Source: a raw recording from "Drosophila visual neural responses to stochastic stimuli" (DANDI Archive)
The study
The authors change ion channel expression, or block synaptic output, in single cell types of the fly motion-detection circuit, and image the direction-selective T4 (light edges) and T5 (dark edges) cells in the optic lobe. Tm3 is an excitatory input to T4.

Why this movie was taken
It is one of many recordings across genotypes, not chosen for what it shows, and may be uneventful. It shows a living female fly overexpressing the potassium channel slowpoke in Tm3; T4 and T5 carry GCaMP6f (brighter when calcium rises). Two-photon, 930 nm. Left: fluorescence, fixed contrast. Right: dF/F against each pixel's 25th percentile in this clip, -74.6% (black) to +501.6% (white), dim pixels damped. The clip covers 0 to 59.69 s in 195 frames, each averaging 4 raw frames (about 0.31 s at the stated 13 Hz; the series header says 3 Hz, taken as an error). It is the first 780 of 12762 raw frames. Visual stimuli were used, but their content and times in this clip are not stored. Stored frames appear motion-corrected; 49 shifted raw frames were moved back, so black margins and jumps may occur. Stripes or uniform flicker are probably stray stimulus light. Scale not recorded; orientation may be rotated or mirrored.

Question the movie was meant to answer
How do T4 and T5 calcium signals behave during visual stimulation when Tm3 is altered, and does input timing affect speed tuning?

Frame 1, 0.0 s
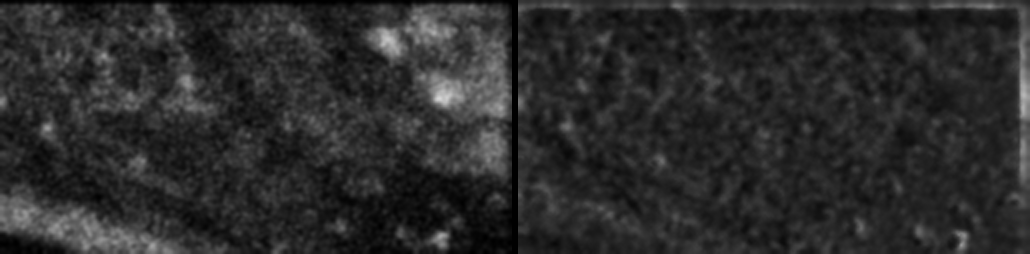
T4 and T5 are the fly's first strongly direction-selective motion cells. T4 dendrites in the medulla compare inputs from neighbouring points in visual space, with Tm3 among the fast excitatory ones, and respond to moving light edges. T5 does the same for dark edges in the lobula, using a largely different set of inputs. Both send axons to the lobula plate, where four layers each represent one direction of motion. Because the comparison depends on relative input timing, a change in Tm3 kinetics could shift the speed T4 prefers. Slowpoke is a calcium-activated potassium channel, so extra copies probably repolarize Tm3 sooner and shorten its signal, while T5 should be less directly affected.

At this moment T4 and T5 appear to be near resting calcium. GCaMP6f fluorescence outlines mottled neuropil, a few brighter patches on one side and a brighter band at the opposite corner, but dF/F is low and grainy almost everywhere, including the close-up. The bright patches therefore probably reflect dense labelled processes or high resting indicator signal rather than a response. They could be axon terminals, though this frame alone cannot assign them to T4 or T5, or to a layer. The bright dF/F margins come from frame shifting, not calcium.

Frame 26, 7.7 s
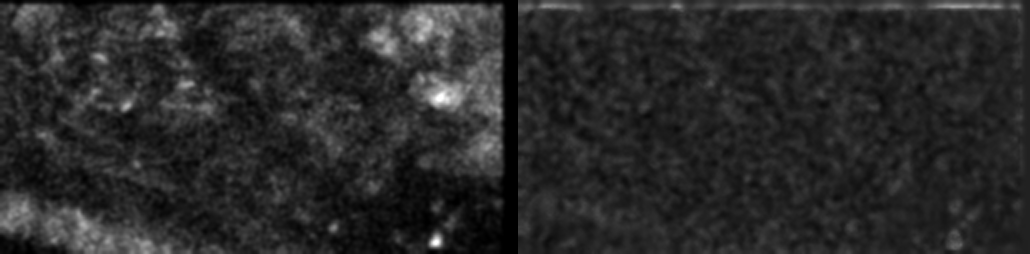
T4 and T5 stay near resting calcium through these 7.7 s, with no coordinated rise in any part of the neuropil. dF/F remains grainy and low, while the brightest patches hold their place and barely register in it, which supports the earlier reading that they are densely labelled or high-resting-signal processes rather than responding ones.

One small bouton-like spot at the edge of the neuropil opposite those patches is clear at 0 s, fades, and returns near 6.5 s. It reappears when the tissue returns to a similar position, so brain movement carrying it through the focal plane explains it better than calcium.

Moving edges in other flies usually drive strong T4 and T5 signals, so the screen was probably static or blank here, or the motion missed these cells' receptive fields. With no stimulus record, this quiet cannot be credited to slowpoke in Tm3, which should in any case largely spare T5.

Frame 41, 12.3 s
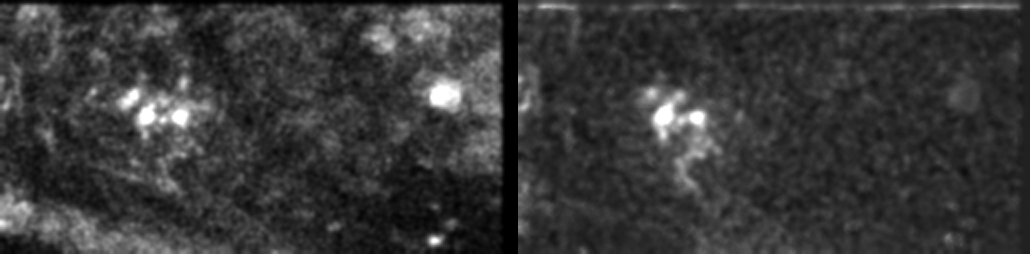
T4 or T5 cells respond in sequence while the whole field brightens slowly from about 8.3 s. The added light is nearly equal over bright and dim tissue and follows no process, so it is probably stray light from a brightening screen rather than calcium. A control fly and another fly of this genotype brighten on nearly the same schedule in their own recordings.

Thin processes near the corner band, probably axons or fine neurites, rise weakly from 8.9 to 10.2 s. At 11.1 s a small spot lights at the dark border of the neuropil. Activity then moves inward through neighbouring groups at each step, to a patch with a trailing fibre at 11.7 s, a small saturated cluster at 12.0 s, and bouton-like swellings with a thin branch at 12.3 s. Landmarks stay within a pixel of their usual place, so calcium entry explains this better than movement.

Neighbours firing in order during a brightening suggest a light edge crossing adjacent receptive fields in the retinotopic map. Light edges drive T4, so T4 cells are the likelier responders, though the indicator cannot separate them from T5. This does not yet test Tm3.

The brightest patch, earlier read as unresponsive, rises by about a third at 12.3 s without moving, so its high baseline probably masked a responsive structure.

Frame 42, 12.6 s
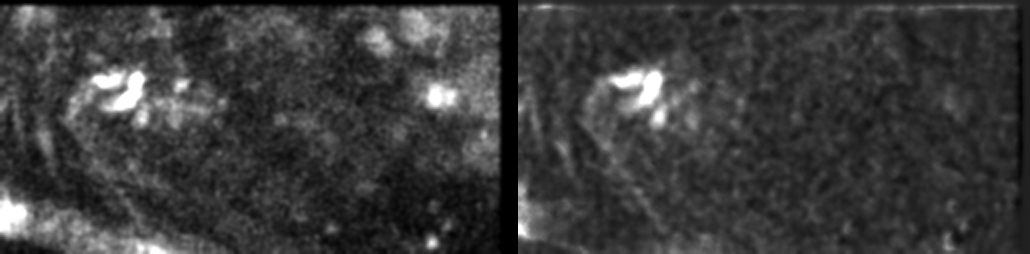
Calcium activity passes to a neighbouring group of T4 or T5 processes within one 0.3 s step. The swelling farthest along the earlier cluster, together with its thin branch, drops almost to baseline. Elongated, bouton-like processes on the other side saturate, and one spot near the old cluster's centre stays active. Landmarks elsewhere shift far less than the activity does, so lateral drift cannot explain the handover, although a small change in focus could add to it.

A faint fibre now runs from the active group toward the bright corner band, whose end also brightens. It is probably a neurite of a responding cell, though contact is not resolved. The handover continues the course taken since 11.1 s, away from the dark border, and the stray screen light is still rising. Both fit a light edge sweeping across the retinotopic map, probably read out mainly by T4. The edge's real speed is not recorded, so this gives no measure yet of Tm3's effect on timing.

The brightest patch is already falling but still stands above its usual level. It rose before the tissue shifted, so a brief calcium rise explains it better than movement, though focus could contribute.

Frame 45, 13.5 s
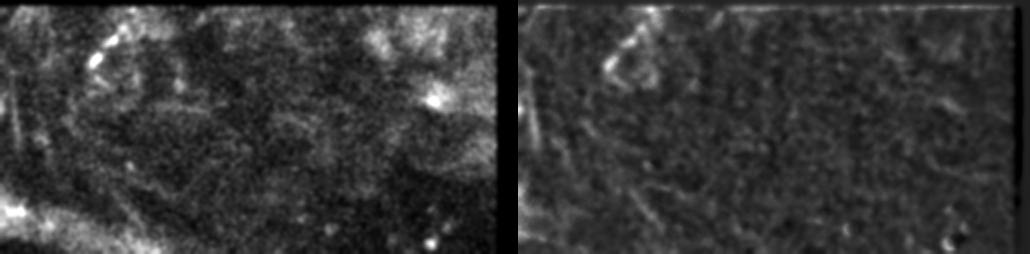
The active T4 or T5 group peaks and then largely recovers within about a second. Around 12.9 s its swellings are still saturated, and the neurite that was faint before brightens along its length. It now looks continuous from the cluster toward the corner band, which strengthens the idea that it belongs to a responding cell. It is probably an axon or main neurite carrying calcium along with the boutons.

By 13.2 s the cluster has thinned to a ring of swellings, and a beaded process lights up toward the nearest tissue edge. At 13.5 s that chain is the strongest signal left and is dimming, while thin fibres near the corner band and the band's end also remain raised. The beads look like boutons strung along one fine process. The fading probably combines calcium clearance with GCaMP6f's own decay, which limits how much this says about Tm3 timing.

The stray screen light levels off at about 13 s, as the activity reaches this far edge of the neuropil. That fits a light edge finishing its pass. The tissue has shifted slightly, so changing focus may still explain part of the change in the fine fibres.

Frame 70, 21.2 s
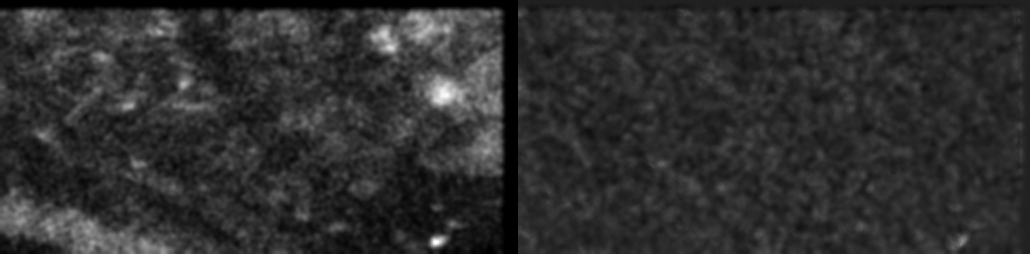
The responding T4 or T5 cells return to resting calcium by 14.8 s and stay there through 21.2 s. The beaded chain loses its signal within 1.3 s, and the fibres near the corner band fade with it, which fits calcium removal by pumps and exchangers plus GCaMP6f's own decay. Dim swellings and neurites remain where the cluster was active, so the processes are still partly in view and loss of focus alone is an unlikely cause. No second wave follows: the faint spots near the old chain at 16.0 s barely exceed the noise.

The stray screen light stays high and steady until about 20 s, so the cells fall silent although the screen apparently remains bright. That is expected of motion detectors, which respond to a passing edge much more than to constant light. It also means that the faintly raised dF/F across the whole field in this period is probably stray light, not lasting calcium. From about 20.5 s the light begins to fall, with no response yet in view.

Without the stimulus itself or a matched control response, neither the recovery nor the silence can be attributed to slowpoke in Tm3.

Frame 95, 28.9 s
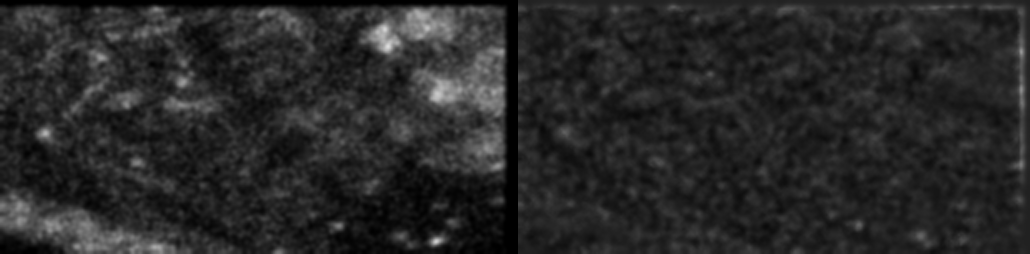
A second bout of calcium activity sweeps through T4 or T5 processes while the stray screen light is falling. The neuropil is at rest at 22.5 s. A thin fibre beside the corner band brightens at 23.1 to 23.4 s, and by 23.7 s a row of bouton-like swellings near the dark border of the neuropil is strongly active. Activity then spreads inward at 24.0 s, weakens as it crosses the middle at 24.3 s, and recovers in swellings on the far side at 24.6 to 24.9 s before fading near the tissue edge by 25.5 s. All is quiet from 26.5 to 28.9 s, with the light low and steady.

This is one travelling response rather than two separate groups. It takes nearly the same course as the first bout, at about a fifth of the imaged width per second. The tissue shifts by only a few pixels, so movement cannot carry the signal this far, although it may distort the fainter middle part.

A fall in screen light suggests a dark edge moving the same way as the earlier light edge. T5 is tuned to dark edges, so these are probably T5 processes, which would be driven largely without Tm3. The activity covers less area than the first bout, but this could reflect focus, labelling or stimulus as well as cell type.

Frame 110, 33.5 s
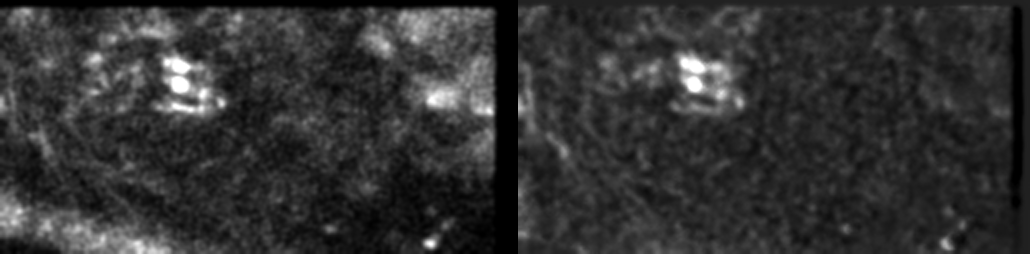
After several seconds at rest, T4 or T5 cells enter a third bout as the stray screen light rises again from about 32.3 s. The first to respond, at 32.9 s, are swellings and a short process close to the nearest tissue edge, with thin fibres beside the corner band. By 33.2 s a beaded row there is active, and by 33.5 s the peak has moved inward to a compact group of bouton-like swellings. Two of these saturate dF/F, with smaller varicosities and short processes around them.

The weaker neighbours toward the tissue edge therefore look like cells already past their peak. The compact group sits where dim swellings were visible at rest, so already labelled processes are probably filling with calcium. The tissue has shifted slightly, but the far bright patches hardly change in dF/F, so movement alone cannot produce this rise.

The first bout ended near this edge; this one begins there, so activity is probably travelling the opposite way. A second brightening with a new direction would fit a light edge returning across the visual field and driving mainly T4. Terminals of T4 and T5 cells with different preferred directions end in different lobula plate layers (PMC5042512), so another subtype may be responding. Nothing here isolates Tm3.

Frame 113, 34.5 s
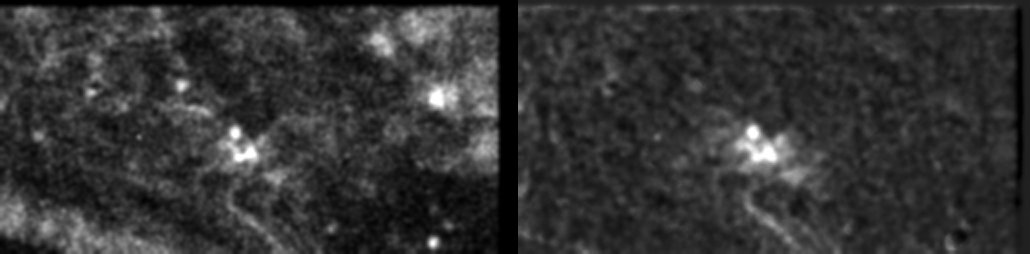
Calcium activity sweeps through neighbouring T4 or T5 processes in one direction, in steps of about 0.3 s. The two swellings saturated at 33.5 s give way at 33.8 s to swellings and an elongated process farther from the tissue edge. By 34.2 s the peak has moved on again, and by 34.5 s only a small cluster farther along is strongly active, with the starting site near baseline. The distant bright patches barely move, so drift cannot carry the signal this far, though a focus change may alter shapes.

The fibres shift too. Those near the corner band fade, and one beyond the cluster lights at 34.2 s, then dims; these are probably neurites of successive responding cells.

The wave runs back along nearly the course of the first bout, in the opposite direction, at a similar pace of about a fifth of the imaged width per second. Activity spreading through a fixed local network would have no obvious reason to reverse like this, whereas a light edge moving the other way would cause it. The still-rising screen light supports that reading and points to T4. With a similar pace in each bout and no record of the edge's real speed, the sweep cannot show Tm3's effect on tuning.

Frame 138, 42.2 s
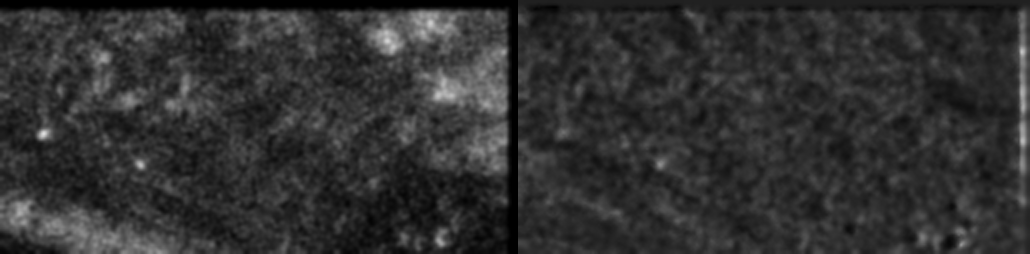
T4 or T5 cells finish the sweep, and activity then appears in processes near the corner band. The wave reaches the dark border of the neuropil at 34.8 to 35.1 s, about where the first bout began. One small bouton-like spot there stays modestly raised until about 36.0 s.

At 36.9 s a straight fibre, a small swelling with a short branch and a separate curved process brighten together, along with part of the band. These look more like axons or main neurites than bouton clusters, and the band may hold other parts of the same cells, though no connection is resolved. The curved process fades by 38.2 s, the rest by 39.7 s. Distant landmarks shift by only a few pixels, so calcium explains this well.

A straight fibre in much the same place rose weakly at 8.9 to 10.2 s, before the first sweep; here the fibre follows the sweep. An edge crossing the same receptive fields in the opposite order would produce that reversal, and the stray screen light is still completing its rise.

The cells then stay near rest through 42.2 s while the screen light stays high. The spots at 42.2 s come with a tissue shift and probably a focus change. Tm3's effect remains untested.

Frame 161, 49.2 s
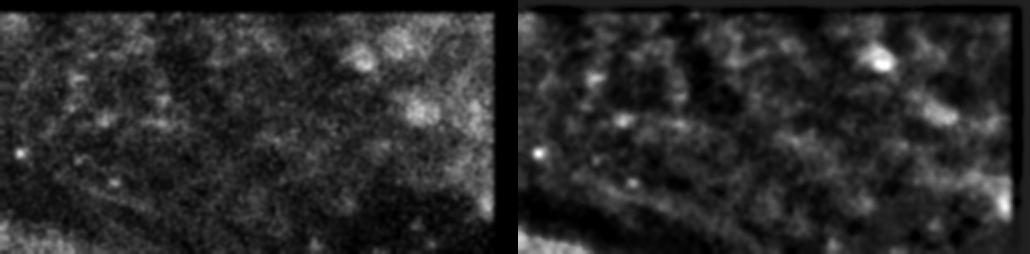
A fourth bout crosses T4 or T5 processes as the stray screen light falls again from about 44.5 s; then the whole brain moves. Calcium is at rest through 44.6 s. Swellings near the tissue edge rise at 45.2 s, others farther in at 45.5 and 45.8 s with several thin fibres, and a spot beyond them at 46.2 s. The pair of faint spots at 46.8 s, near the dark border, is probably the tail of this wave. It follows the third bout's direction at a similar pace, and its pattern overlaps that bout more than either of the first two. A dark edge moving the same way would explain this, so T5 is the likelier responder. The brain begins to shift during the bout, but only by a few pixels in view, far less than the wave travels.

The widespread dF/F rise at 49.2 s is probably not calcium: the band, patches and small spots are all displaced together, with little change in fluorescence, so each structure is measured against another's baseline. The blurred neuropil at 48.0 s and the return of two fine spots at 49.2 s suggest that focus changed too.

If these are T5 cells, they receive little or no direct Tm3 input, so this response says little about slowpoke in Tm3.

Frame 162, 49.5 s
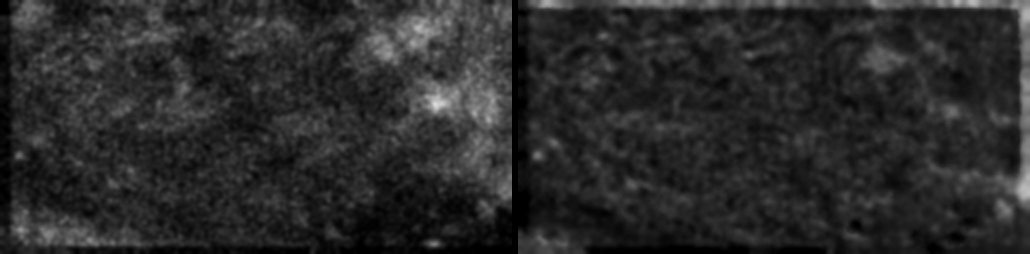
T4 and T5 are probably still near resting calcium, and the brain has moved back toward its usual position. Within one 0.3 s step, the bright patches and neighbouring neuropil shift together, and dF/F falls almost everywhere at once, including around the patches themselves, which remain bright in raw fluorescence. Calcium clearance, slowed further by GCaMP6f's own decay, would not move structures in this way. The drop therefore strengthens the 49.2 s reading that the widespread rise was displacement rather than a shared response.

Weak dF/F remains where the patches and fine spots sat before. Those traces probably come from part of this averaged frame still being displaced, though a little residual calcium cannot be excluded. The fine spots fade in fluorescence too, perhaps because focus changed. The bright margins are not calcium.

The displacement may reflect muscle contraction or struggling by the living fly, but its source is not visible. It says nothing about Tm3 or speed tuning.

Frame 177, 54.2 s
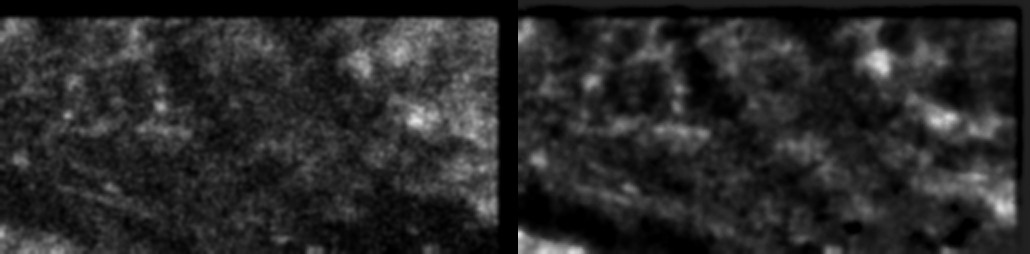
T4 and T5 probably remain near resting calcium throughout. From 50.5 to 53.5 s no group of processes rises together. The fine bouton-like spots come and go between frames without building into a response, so small focus changes explain them at least as well as calcium.

The sudden widespread dF/F rise at 54.2 s is probably not activity either. The bright patches, corner band, fine spots and fibres all move by about the same amount in the same direction, while their fluorescence barely changes. Shared visual drive would brighten selected cells without moving them.

The black margins shift by a similar distance, so frame realignment accounts for most of this jump. The earlier suggestion of muscle contraction or struggling at 49.2 to 49.5 s was therefore too biological: realignment may explain that episode too, though real movement could have prompted it. Local calcium changes could be hidden at 54.2 s, and nothing here tests Tm3 or speed tuning.

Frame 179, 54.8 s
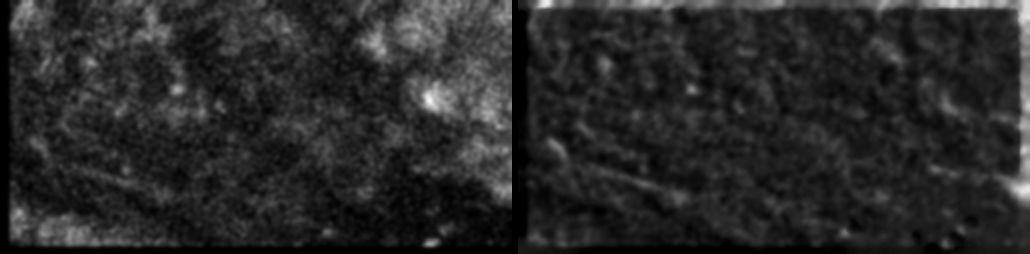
T4 and T5 show no shared calcium response over this 0.6 s; most of the apparent recovery is tissue position being restored. The bright patches, corner band and fine spots move back together, and dF/F collapses across the neuropil while the patches stay bright in fluorescence. At 54.5 s the processes are smeared along the direction of the shift and a bouton-like spot loses definition, then both sharpen by 54.8 s, as expected if one averaged frame mixes positions. The black margins reverse sides too, supporting realignment as the main cause of the 54.2 s jump.

Once the tissue settles, a straight fibre beside the corner band and a short curved process near it remain modestly raised. They resemble the neurites active at 36.9 s, so they may carry a small calcium rise. But a slight offset remains, leaving similar thin edges around the patches, so displacement or focus could also explain them. The bright margins are not calcium, and Tm3's effect remains untested.

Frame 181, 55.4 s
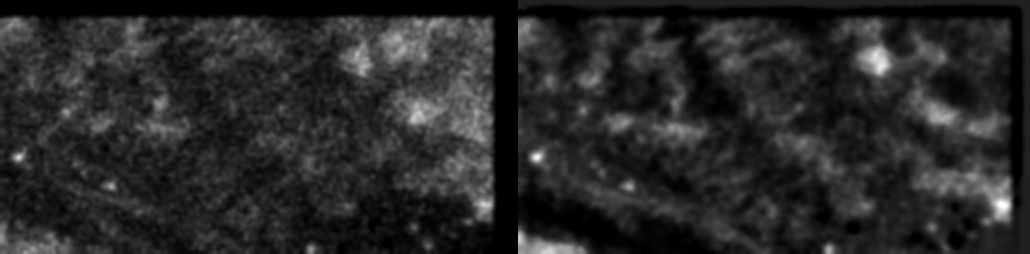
T4 and T5 probably stay near resting calcium, while the brain's position and focal plane change. At 55.1 s the straight fibre and curved process near the corner band remain modestly raised, but so do thin edges around the bright patches. A lingering offset or focus change therefore still explains them as well as calcium does.

By 55.4 s the patches, swellings and band have moved together and dF/F rises broadly, with little matching gain in fluorescence, so this is displacement rather than shared visual drive. Two fine spots sharpen, one roughly where the curved process should now lie, while the straight fibre and a nearby swelling fade. A purely lateral shift cannot do that, so the plane probably crosses these processes at a different depth, though local calcium could add to the spots.

The 54.2 s note may have leaned too far toward realignment: real brain movement, cause unseen, may underlie these jumps. Tm3's effect remains untested.

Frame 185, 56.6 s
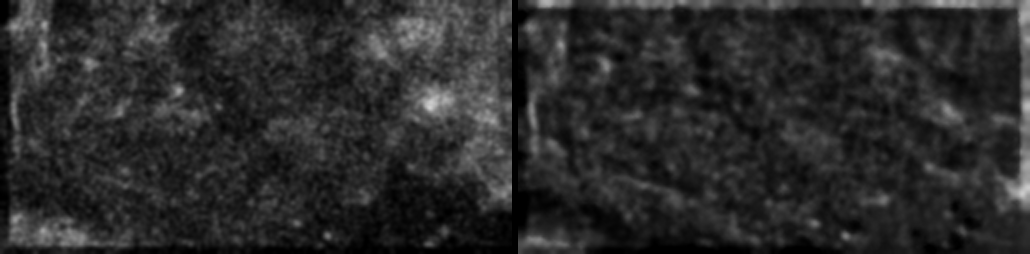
T4 and T5 show no shared calcium response, and most of this interval is the brain settling back toward its usual position, but one local response probably begins at its end. The corner band and bright patches stay raised in dF/F while displaced through 56.3 s. By 56.6 s they have moved back together and dF/F falls across the neuropil, although band and patches remain bright in fluorescence. That pairing points to displacement rather than calcium clearance.

The two fine spots weaken by 55.7 s and are lost at 56.0 s, when a bright patch also blurs; the patch and one spot partly return at 56.3 s. Such joint loss and recovery fits focus change or mixed positions within an averaged frame better than separate calcium transients.

A long, thin process above the corner band, faint at 56.3 s, is clear and modestly raised at 56.6 s, with a second short process beyond it. Processes in the same places rose at 8.9 to 9.5 s, early in the first brightening of the screen and without any displacement. Their return therefore fits calcium entry in T4 or T5 neurites as a new stimulus pass begins, though the returning tissue may help bring them into view. Tm3's effect remains untested.

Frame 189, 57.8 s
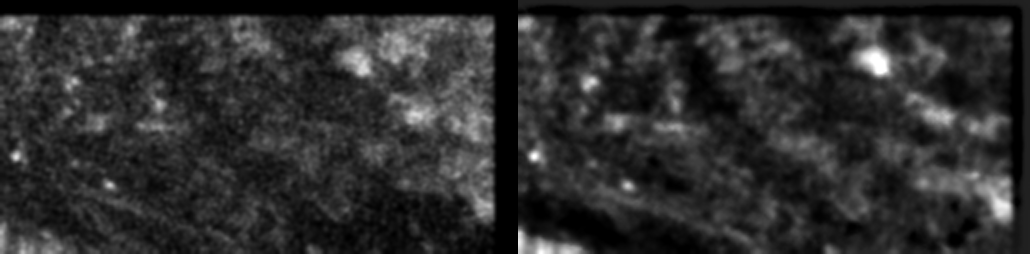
A small group of T4 or T5 neurites responds near the corner band, and then the brain image jumps again. The thin process seen at 56.6 s weakens at 56.9 s, but a thicker process beyond it, toward the tissue edge, brightens and stays raised through 57.2 s. The same processes rose at 8.9 to 9.5 s, 48 s earlier, and the pattern now matches that moment far better than any other. A calcium response to a repeated stimulus explains this better than focus. The stray screen light is also starting to rise, as it was then, which points to a light edge and so mainly to T4.

At 57.5 s the processes blur. By 57.8 s patches, band and swellings have all shifted together, and dF/F rises broadly with little matching gain in fluorescence. The dark margins shift with them, so realignment again contributes. One bright patch saturates mainly because it now sits over a dim baseline, though its fluorescence may also rise slightly.

Two bouton-like spots sharpen near the corner band, beyond what a lateral shift explains. They resemble the pair at 55.4 s, suggesting that these displacements repeatedly bring a similar depth into focus, although local calcium could add. Tm3's effect remains untested.

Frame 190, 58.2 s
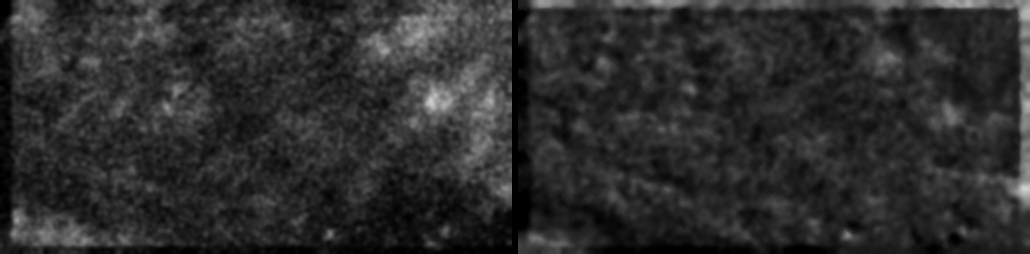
T4 and T5 again show no shared calcium response; the widespread signal at 57.8 s disappears because the brain image returns toward its usual position. The bright patches, corner band and the swellings across the neuropil move back together within one 0.3 s step, and dF/F falls almost everywhere while the band and one patch stay bright in fluorescence. The dark margins switch sides too, so realignment contributes.

The patch that saturated dF/F becomes more diffuse and drops close to its surroundings, which supports displacement over a dim baseline as the main cause, though a small calcium fall could be hidden. The two bouton-like spots near the corner band vanish rather than moving with their neighbours. A different focal depth explains their loss best, though a brief calcium transient is not excluded.

Small spots at the edge opposite the bright patches reappear with dark dF/F traces beside them, so a slight offset remains. Tm3's effect remains untested.

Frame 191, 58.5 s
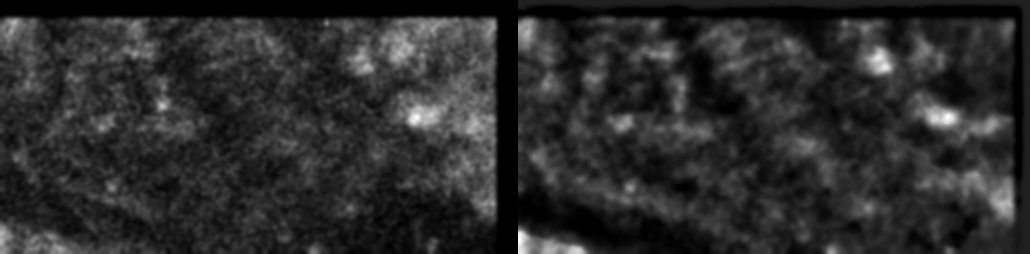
T4 and T5 still show no shared calcium response; the brain image jumps away again only 0.3 s after nearly returning. The bright patches, corner band, swellings across the neuropil and fine edge spots all move in roughly the same direction, and dF/F rises broadly without a matching gain in fluorescence. The patches saturate mainly because they now lie over dimmer baselines, while the band leaves a dark trace where it sat before. Calcium entry would brighten selected processes where they are. The black margins shift too, so realignment contributes again.

A bouton-like spot and a faint thin fibre reappear beside the corner band, near where the pair sharpened at 57.8 s. Their return with displacement supports the idea that a similar depth comes back into focus, although a small local calcium rise is not excluded. One bright patch also looks more compact, which fits sharper focus as well as slightly higher calcium. Tm3's effect remains untested.

